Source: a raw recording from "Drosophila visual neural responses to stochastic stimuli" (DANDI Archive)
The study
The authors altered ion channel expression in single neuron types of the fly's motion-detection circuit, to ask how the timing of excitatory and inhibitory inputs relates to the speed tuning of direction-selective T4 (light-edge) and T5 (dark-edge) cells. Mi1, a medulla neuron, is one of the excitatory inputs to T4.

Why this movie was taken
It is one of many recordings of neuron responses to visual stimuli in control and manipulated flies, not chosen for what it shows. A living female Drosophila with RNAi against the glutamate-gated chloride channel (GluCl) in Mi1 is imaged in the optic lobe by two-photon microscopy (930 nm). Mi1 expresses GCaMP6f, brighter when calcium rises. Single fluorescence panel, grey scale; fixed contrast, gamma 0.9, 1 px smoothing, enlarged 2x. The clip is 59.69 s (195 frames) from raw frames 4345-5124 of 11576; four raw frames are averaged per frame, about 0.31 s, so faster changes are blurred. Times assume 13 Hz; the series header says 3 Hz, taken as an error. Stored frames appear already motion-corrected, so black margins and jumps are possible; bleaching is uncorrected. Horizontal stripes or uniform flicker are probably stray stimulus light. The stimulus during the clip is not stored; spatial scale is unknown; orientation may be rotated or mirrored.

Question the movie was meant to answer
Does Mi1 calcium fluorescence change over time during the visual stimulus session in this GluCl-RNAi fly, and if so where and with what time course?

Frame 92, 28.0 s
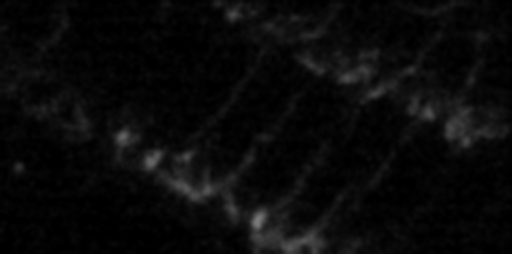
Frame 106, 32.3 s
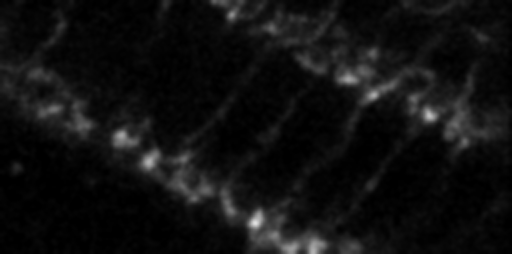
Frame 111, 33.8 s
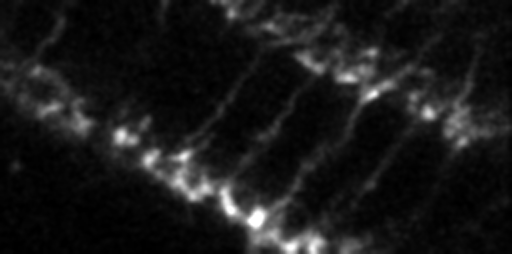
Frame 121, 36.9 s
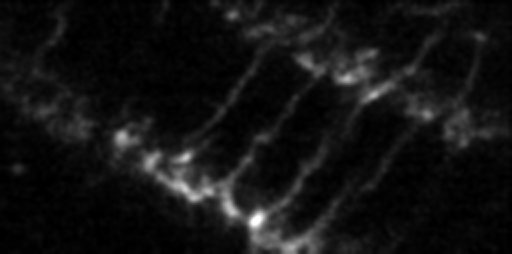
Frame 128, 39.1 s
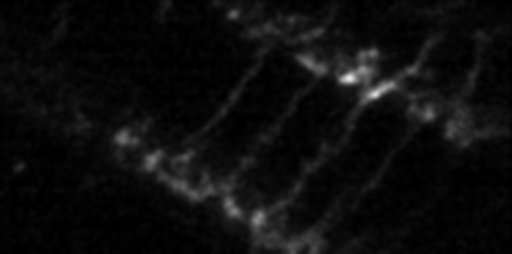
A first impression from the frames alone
Mid-medulla arbors raise calcium while the terminals stay low, after the broad rise has ended. At 28.9, 30.5 and 39.1 s the central arbors are among the brightest structures, while the terminals sit near their low level and the connecting neurites rise only modestly. Known: different calcium sources and local inputs can make calcium compartment-specific within one neuron. Inference: local input in M5 (L1 or another medulla cell) may open channels near the arbor, while inhibition at M9/10 or weak spread keeps the terminals quiet. Mi1 could then signal in the mid-medulla without proportionate output to T4. The flare falls in the low half of the cycle, so it could also answer a different part of the stimulus from the broad rises. GluCl knockdown might have unmasked it, but there is no control to say so.

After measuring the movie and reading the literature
One Mi1 cell's dendrite brightens, terminal barely follows
In one fly, a single visual neuron twice showed near-full calcium brightness in its upper branches, between rises shared by the whole field, while its far axon and the likely terminals rose only slightly; the cause was not tested.

Untested first: the stimulus log, the 13 Hz frames, a red marker, voltage, sure terminal assignment and matched controls were not available. What follows is a pattern in one cell; its cause is inferred.

Mi1 has dendrites in medulla layers M1 and M5 and terminals near M9/10, where it excites T4. In this GluCl-RNAi fly the whole field brightens about every 10 s, arbors and terminals together. The question was whether two central arbors brighten alone between those rises.

They do, clearly in 2 of 5 complete low phases, partly in 2 more, and not in the first. All is low at frame 92. Over frames 93-104 the arbors reach 1.18 and 0.77 of a broad rise, while the terminal regions reach 0.08-0.20. A reference spot, the other arbors and the registration do not explain it. Frame averaging is linear and cannot create it, though a single plane could miss the cell's own terminal.

The two arbors are most likely one cell. With the shared rise regressed out, both arbors, a neurite heading towards M1 and a descending axon appear as one connected shape. The event therefore covers the visible dendrite side, not M5 alone. The descending axon falls from about 0.35 to 0.08.

The fade is not clean everywhere. In frames 124-132 the middle of the axon reads 0.94 and terminal regions up to 0.45, partly the tail of the previous rise; at frame 63 two terminal regions reach 0.43-0.50; other columns' neurites read 0.21-0.28 in frames 93-104. One likely terminal, T2, rises from 514 to 751. Terminals follow weakly rather than not at all.

At equal arbor brightness the far axon reads 0.13 in quiet periods and 0.71 in broad rises (17 and 57 frames). This suggests two patterns, but the quiet frames come from few events, and an earlier measure shows T3 differing when the neurite does not, so T3 probably mixes cells. Arbor indicator ceiling remains a serious rival.

Another GluCl-RNAi fly has two cells with slow arbor plateaus and a nearly flat pooled terminal band, but the axon fades in only one. A third GluCl fly, this fly's other recording and the one control lack a convincing case. No link to the knockdown can be claimed.

Local drive that spreads poorly is the simplest account, about even odds. Strong dendritic with weak axonal calcium is known in blowfly tangential cells; L3/L5 input gives Mi1 a plausible source. The source paper could not be opened. I rate this a new case of a known kind.

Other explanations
1. Indicator ceiling in the arbor or threshold at the terminal (about 25%): a moderate input looks full-size in the dendrite while terminals need more. Against: with arbor at 0.60 in broad rises (15 frames) T3 is 0.75, yet with arbor at 0.90 in low frames (10 frames) T3 is 0.36. But T3 may include other cells, so not excluded; it also overlaps with the main explanation.
2. The quiet terminals belong to other cells or the cell's own terminal is out of plane (about 15%). For: terminal assignment is uncertain, T3 is probably mixed, T2 follows better than T3. Against: continuous shape into the terminal band; the far axon itself is low in frames 93-104.
3. Stray light, focus, motion, bleaching (<3%): neighbours, spot and registration unchanged.
4. Source of the drive: a local part of the visual stimulus, spontaneous activity or dendrite stress; compatible with the main explanation and not separable without the stimulus log. Events are not in every low phase (none at 27-37).
5. GluCl knockdown unmasked it: cannot tell. 2 of 3 knockdown flies show something related, 0 of 1 control; planes and layers differ.
6. Inhibition at M9/10 keeps the terminals quiet (first reader): possible, no test here.

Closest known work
Nearest opened: PMC2876097: in blowfly tangential cells, dendritic regions show strong calcium while the axon shows only weak calcium. Same: dendrite-biased calcium within one fly visual neuron. Differs: large wide-field cells, dye-filled, known motion stimulus. Left as new: one Mi1 case, calcium only.
PMC13211874 (opened): GABAergic C2 contacts Mi1; silencing it enlarges Mi1 calcium at axon terminals; C2 arborises in M1, M5, M8, M10. Same cell and indicator; no arbor-terminal comparison in the passages read.
PMC7655108 (opened): Mi1 dendrites lie in M1 and M5; Mi1 receives cholinergic input from L3 and L5. Plausible source; no Mi1 calcium in passages read.
PMC6079023 (opened): Mi1 calcium from a layers 8-10 ROI only.
PMC8891015 (opened): GluCl knockdown depolarises T4 and raises input resistance; T4, not Mi1.
A subcellular voltage-and-calcium imaging paper recalled from memory could not be opened (PMC5606228): a lead only, and it could already report layer differences in Mi1.

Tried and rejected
Motion or shift: rejected (a first attempt in a check failed on a library argument). Field-wide light: rejected. Arbors A and B as separate cells: disfavoured. Strict confinement to M5: rejected. A fixed arbor-to-terminal relation: not supported for the displayed fluorescence, with the T3 mixing caveat.
Part of a check failed (low-frame regression); the low-frame map was redone in a check. The M1-ward neurite is unstable after local subtraction (1.85-2.86), so that number is not used. rec_15982799 at frame 168 is a shifted frame.
Processing: averaging four raw frames is linear, so it cannot make a 12-frame arbor-only event, but it hides onset order and could dilute brief terminal transients. The 1 px smoothing and enlargement mix neighbours and would blur, not create, the difference. A single plane could miss the cell's own terminal. The clip is 780 of 11576 raw frames, so how often this happens over the session is unknown. Gamma and contrast were inverted before measuring.

